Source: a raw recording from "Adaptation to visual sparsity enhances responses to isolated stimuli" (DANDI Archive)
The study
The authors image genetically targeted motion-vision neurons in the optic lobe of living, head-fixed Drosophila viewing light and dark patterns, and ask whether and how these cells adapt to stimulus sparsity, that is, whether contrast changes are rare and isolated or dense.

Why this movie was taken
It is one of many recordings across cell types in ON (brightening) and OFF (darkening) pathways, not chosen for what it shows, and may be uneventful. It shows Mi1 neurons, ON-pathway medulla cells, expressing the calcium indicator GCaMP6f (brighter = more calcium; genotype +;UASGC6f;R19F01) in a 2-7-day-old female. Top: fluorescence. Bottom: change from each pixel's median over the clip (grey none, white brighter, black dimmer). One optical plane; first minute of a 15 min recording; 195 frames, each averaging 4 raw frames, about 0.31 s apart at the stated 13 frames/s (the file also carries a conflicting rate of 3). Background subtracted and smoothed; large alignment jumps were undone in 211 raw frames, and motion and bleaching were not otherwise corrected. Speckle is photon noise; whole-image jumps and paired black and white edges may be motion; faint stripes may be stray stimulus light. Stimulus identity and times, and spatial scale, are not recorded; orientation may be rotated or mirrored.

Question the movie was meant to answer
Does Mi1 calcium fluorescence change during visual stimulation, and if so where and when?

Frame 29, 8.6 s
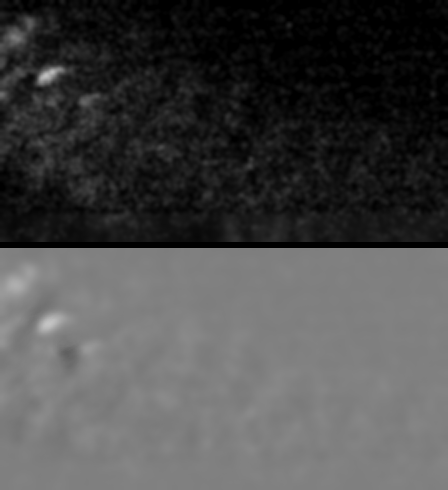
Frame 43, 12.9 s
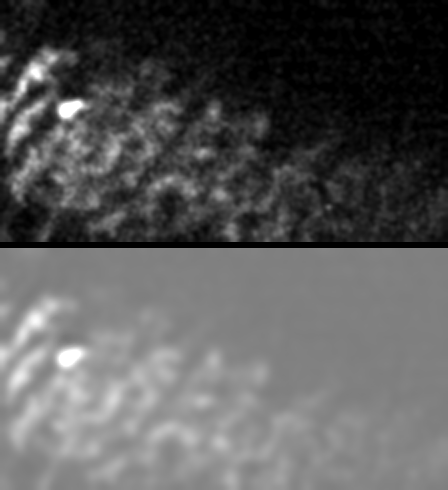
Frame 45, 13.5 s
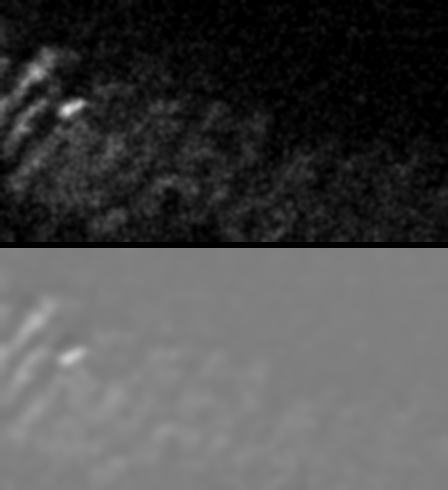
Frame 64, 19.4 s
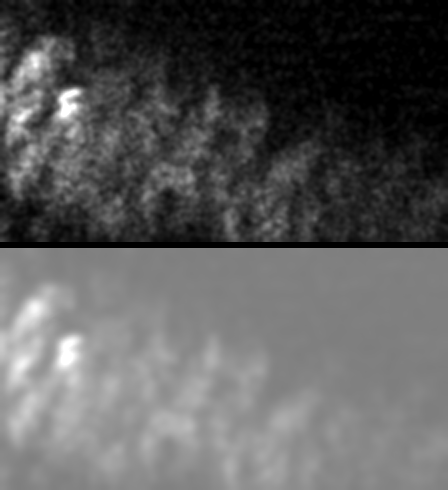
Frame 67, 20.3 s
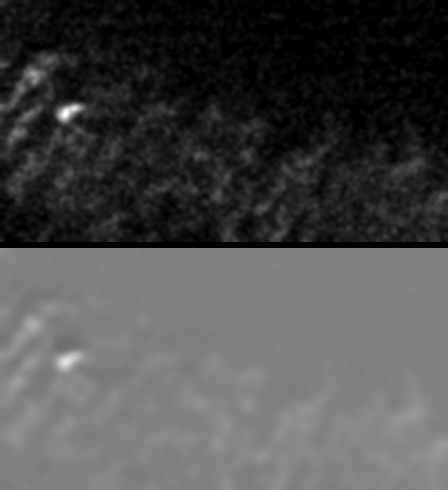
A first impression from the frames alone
Mi1 columns are recruited in opposite orders on successive repeats, nine times in a row. Seen: after about 6.5 s, calcium rises near to far at about 6.9, 19.2, 31.2, 43.6 and 55.6 s, and far to near at about 12.5, 24.9, 36.9 and 49.3 s. At 36.9 s the far side is raised while the near side rests, and at 37.2 s the near side is bright while the far side fades; at 55.4 to 56.0 s the reverse happens. Opposite changes on the two sides are hard to produce by focus or displacement. Known: Mi1 is columnar and retinotopic and responds to brightening. Inferred: a bright edge or bar moves to and fro across the visual map. The background states neither the stimulus nor any spatial order.

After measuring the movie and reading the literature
Opposite activation orders suggest a back-and-forth moving stimulus
In one fly, brightness-sensitive cells light up across the imaged field in one order and then the reverse, nine events in a row about every six seconds, most likely because the fly is shown an edge or bar that moves one way and then back.

The test that would settle the cause, comparison with stimulus logs or receptive fields, cannot be run because neither is in the files. What follows separates the seen order from its inferred cause.

Mi1 cells form a columnar sheet in the medulla. An object crossing the fly's view should activate it in order, and in reverse when moving back. In this one fly and one plane, nine events follow the large 4.3 s transient, about 6 s apart, and their order across the field alternates in 9 of 9. Near-first delays are +0.40 to +0.61 s and far-first delays -0.36 to -0.63 s. Eight of nine are clean (|r| 0.92-0.99); the 6.9 s event nearly vanishes after registration (r 0.20). Forward and reverse profiles are mirror images (r -0.96; -0.89 registered), so flashes with slower cells on one side do not explain them.

Image jumps are frequent, and only the 25.2 s event is free of them; no near-first event is. I therefore moved a synthetic, simultaneous response by the measured shifts: its delay never exceeded 0.02 s in any of nine events. In 8 of 9, near and far change oppositely by over 20% between consecutive frames. Focus changes could not be simulated. Averaging four frames treats all strips alike, and a raw-frame scan of at most 0.077 s in fixed order cannot reverse. Limits remain: delays of one to two averaged frames, weak 2-D maps (r -0.35), and a quiet-window centroid spread (sd 0.38 s) as large as single event values. The evidence is the repeated alternation of half-rise order, not any single centroid.

The pattern recurs every about 24.3 s (autocorrelation 0.91), like a program. Reversal appears in 1 of 2 other Mi1 movies, with a 39.4 s repeat, and in 1 of 5 movies overall. The T4/T5 clip shows sweeps one way; Tm1 and Tm2 clips none. Unlogged, unmatched stimuli make these uncontrolled.

The best explanation is an edge or bar moved to and fro over the retinotopic map (about 92%, inferred). Such stimuli are ordinary: the nearest paper I opened, PMC13211874, starts T4/T5 recordings with ON and OFF edges in four directions. Only this Mi1 display is left as new. The source paper was not found; its archive description does not mention order.

Same-direction intervals alternate near 12.02 and 12.38 s, 6 of 6, beyond simulated sampling error. This hints at two stimulus variants, but event profiles do not separate into two classes, and polarity, speed and timing cannot be told apart. The first reader's observation holds and the inference is well supported; it is a check on the recording, not a discovery.

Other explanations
1) Tissue movement or alignment jumps: frequent, but simulated jumps on a simultaneous response give at most 0.02 s (0 of 9 events), and the jump-free 25.2 s event keeps -0.42 s, r -0.99. In-plane only: focus changes could not be simulated. About 2%. 2) Full-field flashes with region-specific latency: predicts one fixed order; found 0 of 9 pairs of neighbours with the same order. Under 2%. 3) Stray stimulus light: signal follows neurites and arbors and decays over about 1 s. About 1%. 4) Intrinsic travelling wave without a moving stimulus: metronomic reversals make it unlikely, but it is untestable without logs. About 3%. 5) Edge versus bar, light versus dark: undecided within the favoured explanation. Processing: four-frame averaging acts alike on all pixels and the raster takes at most 1/13 s = 0.077 s per raw frame in a fixed order, so averaging and scanning cannot make 0.36-0.63 s delays that reverse; excerpting the first minute affects only how many repeats are seen.

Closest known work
Nearest: PMC13211874 (opened in passages): Mi1 GCaMP6f responds to full-field light and has ternary-noise receptive fields; T4/T5 recordings 'always started by showing ON and OFF edges moving into four directions' at 20 deg/s for ROI selection. Same: Mi1, indicator, kind of stimulus inferred here. Different: the passages read do not plot latency order across the Mi1 array, and the edge protocol there is for T4/T5. Left as new: only the display of the reversing order in one Mi1 plane, an expected consequence of retinotopy. PMC8371135 (opened in passages): Mi1 as a central T4 input; no travelling order in the passages. PMC10673857 (opened in passages): Mi1 responses to expanding discs; no sweep order in the passages. PMC5435463 (not opened): ON motion connectome, background only.

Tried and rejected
Pixel-block latency maps, unregistered: too noisy for a 2-D trajectory (r -0.35); the earlier version failed through NaNs. Registration with +/-30 px search hit its limits in dim frames, and with +/-24 px still gave 23 px in some frames, so wide unregistered strips are the main measure. My first reading that the 43.6 and 55.6 s events were nearly jump-free was wrong: they contain frames with 13-23 px and 16 px shifts; only 25.2 s is jump-free. Dark-edge dips between events: trace about 1.0 before to 0.9 after, inconclusive. Four-class profile correlation: no clean separation. Centroid delays: quiet-window spread too large for single events. The automatic peak finder found five of the nine main events (plus the 4.6 s one), all five with the expected sign.

